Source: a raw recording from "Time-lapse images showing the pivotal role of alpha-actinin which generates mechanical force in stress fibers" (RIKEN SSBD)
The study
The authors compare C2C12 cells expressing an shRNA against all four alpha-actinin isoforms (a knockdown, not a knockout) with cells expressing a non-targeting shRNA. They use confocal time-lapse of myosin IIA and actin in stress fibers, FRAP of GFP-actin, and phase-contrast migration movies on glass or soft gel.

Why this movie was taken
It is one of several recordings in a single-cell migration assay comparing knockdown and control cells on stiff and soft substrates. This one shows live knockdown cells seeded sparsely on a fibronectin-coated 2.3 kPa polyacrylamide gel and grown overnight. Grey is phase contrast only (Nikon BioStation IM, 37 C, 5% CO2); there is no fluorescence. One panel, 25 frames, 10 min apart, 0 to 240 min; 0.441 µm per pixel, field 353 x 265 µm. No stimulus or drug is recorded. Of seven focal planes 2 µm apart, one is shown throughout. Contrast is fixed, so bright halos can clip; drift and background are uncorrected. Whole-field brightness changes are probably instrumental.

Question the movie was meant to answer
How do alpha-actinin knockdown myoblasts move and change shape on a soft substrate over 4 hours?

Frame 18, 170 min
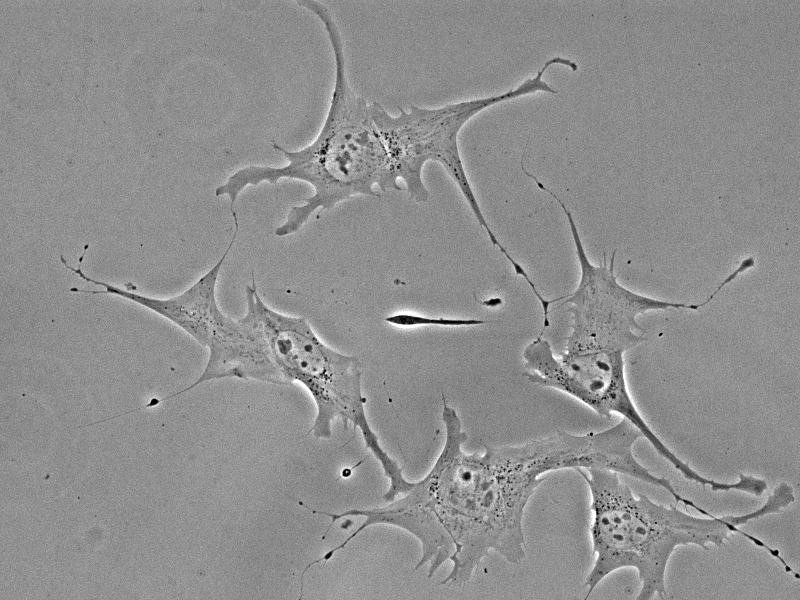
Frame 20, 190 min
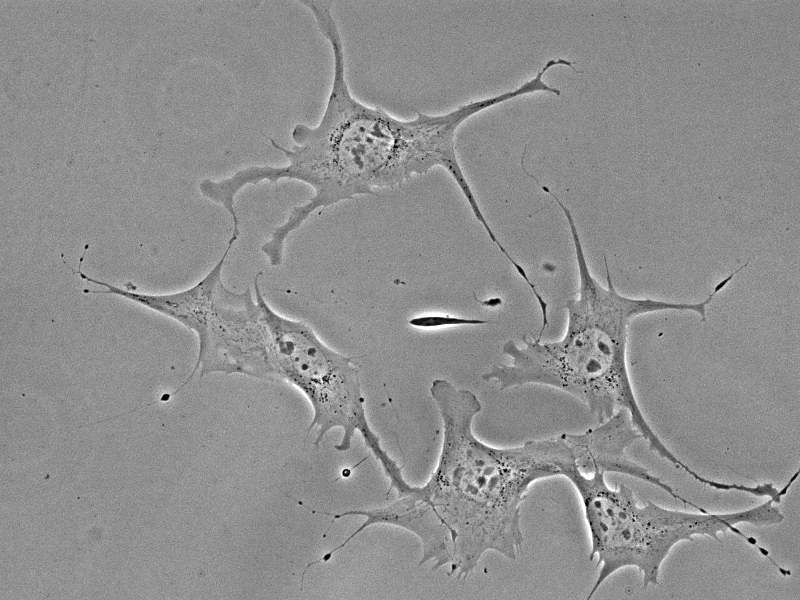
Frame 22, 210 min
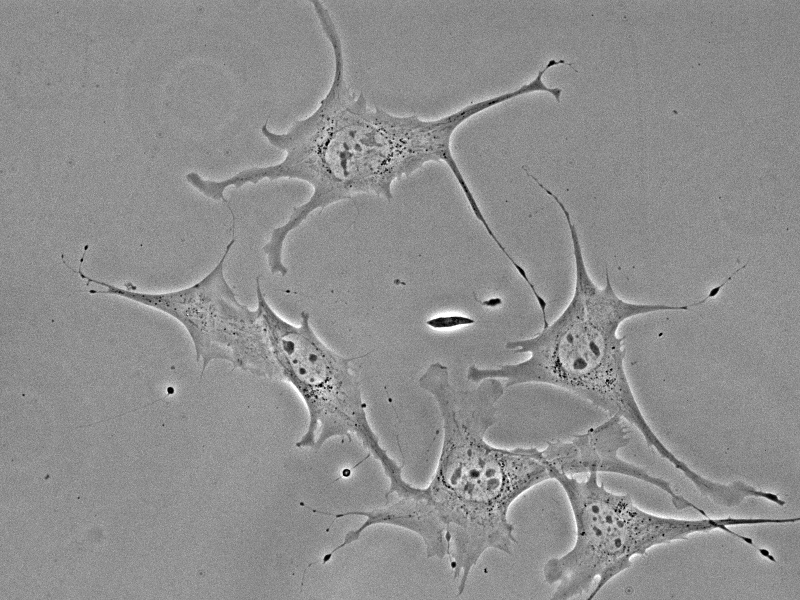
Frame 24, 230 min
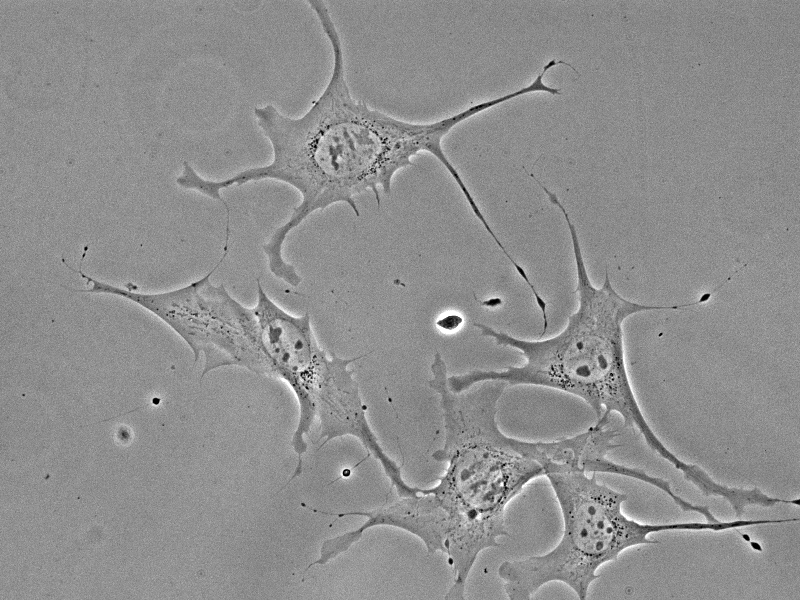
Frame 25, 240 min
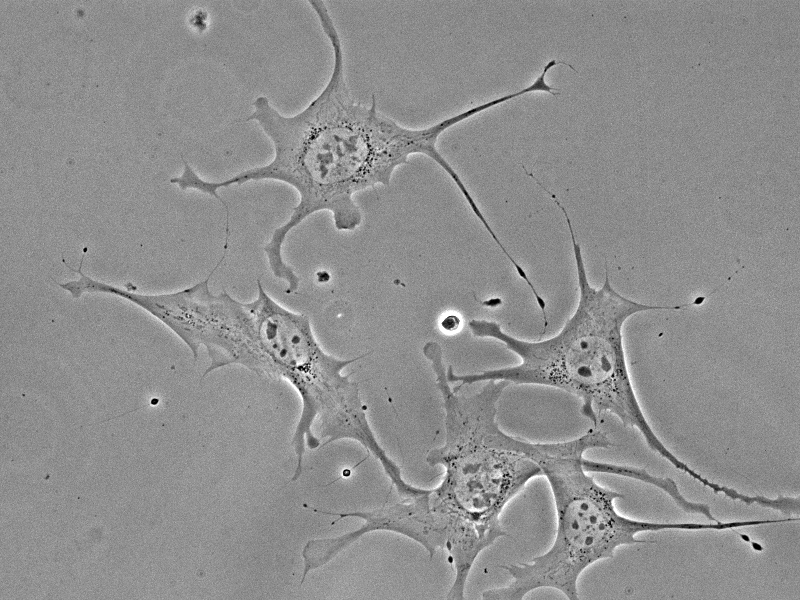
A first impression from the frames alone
A tail piece without a nucleus keeps shortening almost steadily for over an hour and then rounds up. Seen: once its connection to the cell is unresolved at 170 min, the rod shortens from about 42 to about 5 µm by 240 min (measured in the summary), thickens, gains a halo and rounds. From 190 to 210 min both ends move inward. Inference: near-steady shortening fits self-contained actomyosin contraction with progressive adhesion peeling better than a fast decaying elastic recoil. It would imply that contractile units can still shorten a long structure with little alpha-actinin. Rate-limited peeling under stored tension could also be steady.

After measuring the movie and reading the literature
Shed cell tail shortens into a ball
One long tail abandoned by a crawling muscle precursor cell drew itself in over about 70 minutes and became a small ball, but of two other loose rods seen in cells with the same knockdown, one balled up within 10 minutes and one never did, so the slow pace is not a general property of such pieces.

What cannot be tested comes first. The recording is phase contrast only, so nothing shows actin, myosin, adhesions or how much alpha-actinin is left, and neither of two control movies has a clear isolated tail for comparison. The cause, and any link to alpha-actinin, is inference.

What is seen is one event. A knockdown myoblast on soft gel draws away from a long thin tail. The last visible link is a thread at 160 min; by 170 min only a stub remains, though a finer thread could persist. The rod then shortens from about 43 to 6-7.5 um by 240 min, thickens and becomes a haloed ball. Neighbouring debris does not drift, four thresholds agree, and the frames are one unchanged focal plane rather than a projection, so processing did not create the shortening. The clipped halo blurs the last micrometre or two.

Three results qualify the first reader's account. Shortening began before detachment: the far end was moving in at 140-160 min. The near-constant rate (about 0.55 um/min) fits a line better than a simple exponential, but n is 8 and intervals vary from 1.7 to 8.4 um; it sums a far end that slowed from 5.7 to 1.8 um per 10 min and a near tip pinned until 190 min. A small bump suggests that the far half did the shortening at 160-180 min, if the bump is fixed. The volume proxy stays near 160 um3 to 210 min, then falls, probably through the halo.

Only 1 of 3 isolated rods in the knockdown movies behaved this way. A second, in the same movie, kept about 17-27 um for 50 min and was a 5 um ball one frame later. A third, in 0207_4, stayed long and beaded to the end. I read this as pieces under tension whose collapse is timed by adhesion release, at about 55%; three rods of differing size and age cannot establish it. Motor-limited contraction and passive rounding remain open.

The nearest opened paper shows that whole HeLa cells losing adhesion round up through ROCK and actin within about 15 min (PMC10165398). What is new is a single slow time course in a tail piece without a nucleus. The likely source paper (PMC9958379) is not in the open collection, so its silence is unverified; passages of a related review mention no shed tails (PMC11347286). This is an ordinary event, well measured, of modest interest.

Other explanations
Motor-limited contraction of actin bundles with little alpha-actinin (about 18%). For: about six-fold near-linear shortening over an hour. Against: pinned right tip, onset before detachment, 2 of 3 rods behave otherwise; residual alpha-actinin unknown.
Passive surface or cortical tension rounding a viscous thread without motors (about 17%). For: ends as a ball with roughly constant volume proxy to 210 min; beads are common here. Against: needs adhesion or high viscosity to be this slow; not separable by phase contrast.
Degeneration or death of the piece (about 6%). For: dark, compact, strong halo; the area of the second rod fell by more than half on collapse. Against: smooth outline, no blebs resolved.
Simple elastic recoil after snapping (about 3%). Against: lasts over an hour and began before the break. The jump of about 8 um at 160-170 min may include some recoil.
Image artefact (under 1%). The frames are one plane of seven, the same throughout this movie, not a projection or average, so plane choice could not produce the shortening. Fixed contrast clips the halo and can distort the last 1-2 um and the late volume proxy. Ten-minute sampling hides fast steps, and lift-off of an end from the plane could fake a small part of the shortening.

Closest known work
Nearest opened: PMC10165398 (passages). Interphase HeLa cells losing adhesion round up over about 15 min, leave retraction fibres, adhesions slip, and ROCK or actin inhibition impairs it. Same: adhesion loss coupled to rounding. Differs: whole nucleated cells, enzyme-triggered, faster, no knockdown of alpha-actinin. What is left as new: one time course of a tail piece without a visible nucleus doing this over about 70 min.
PMC11347286 (opened, passages): review; cut stress fibres retract fast then slow exponentially; alpha-actinin depletion lowers traction without lowering myosin activity in stress fibres. Same: C2C12 knockdown, 2.3 kPa gels. Differs: stress fibres inside cells.
PMC7842913 (abstract opening only): Bartonella BepC causes fragmentation of cells that fail to retract their rear. Differs: bacterial effector; no fragment kinetics in the text seen.
PMC4552846 (abstract only): anucleate Dictyostelium and leukocyte fragments bleb. Same: pieces without a nucleus stay active. Differs: blebbing, not shortening.
PMC9958379: likely source, not openable.

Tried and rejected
First segmentation searched the wrong rows; discarded. First measurement of the second rod jumped to a neighbouring process; redone in a tighter box. First bump tracker crashed; redone, failing at 190 min, where the position was read by eye. The 0207_4 rod is fitted in a band and its ends jump as faint tips cross threshold; it also grew from a short blob in the first 20 min, so it was extending, not simply static. Only its lack of collapse is used. The beaded tail in 0207_14 belongs to a dividing cell and stays attached until late, and the plane changes at 150 min; not counted. The long process in control 0204_7 may be part of another cell and leaves the field; not counted. A compact dark lump beside the cell in the main movie is debris or an old fragment already compact at 0 min; its history is unknown and it is not counted. The first version of this report cited a PMC id that no tool had returned (PMC7843012); removed. Searches for shed-fragment contraction found no direct match.

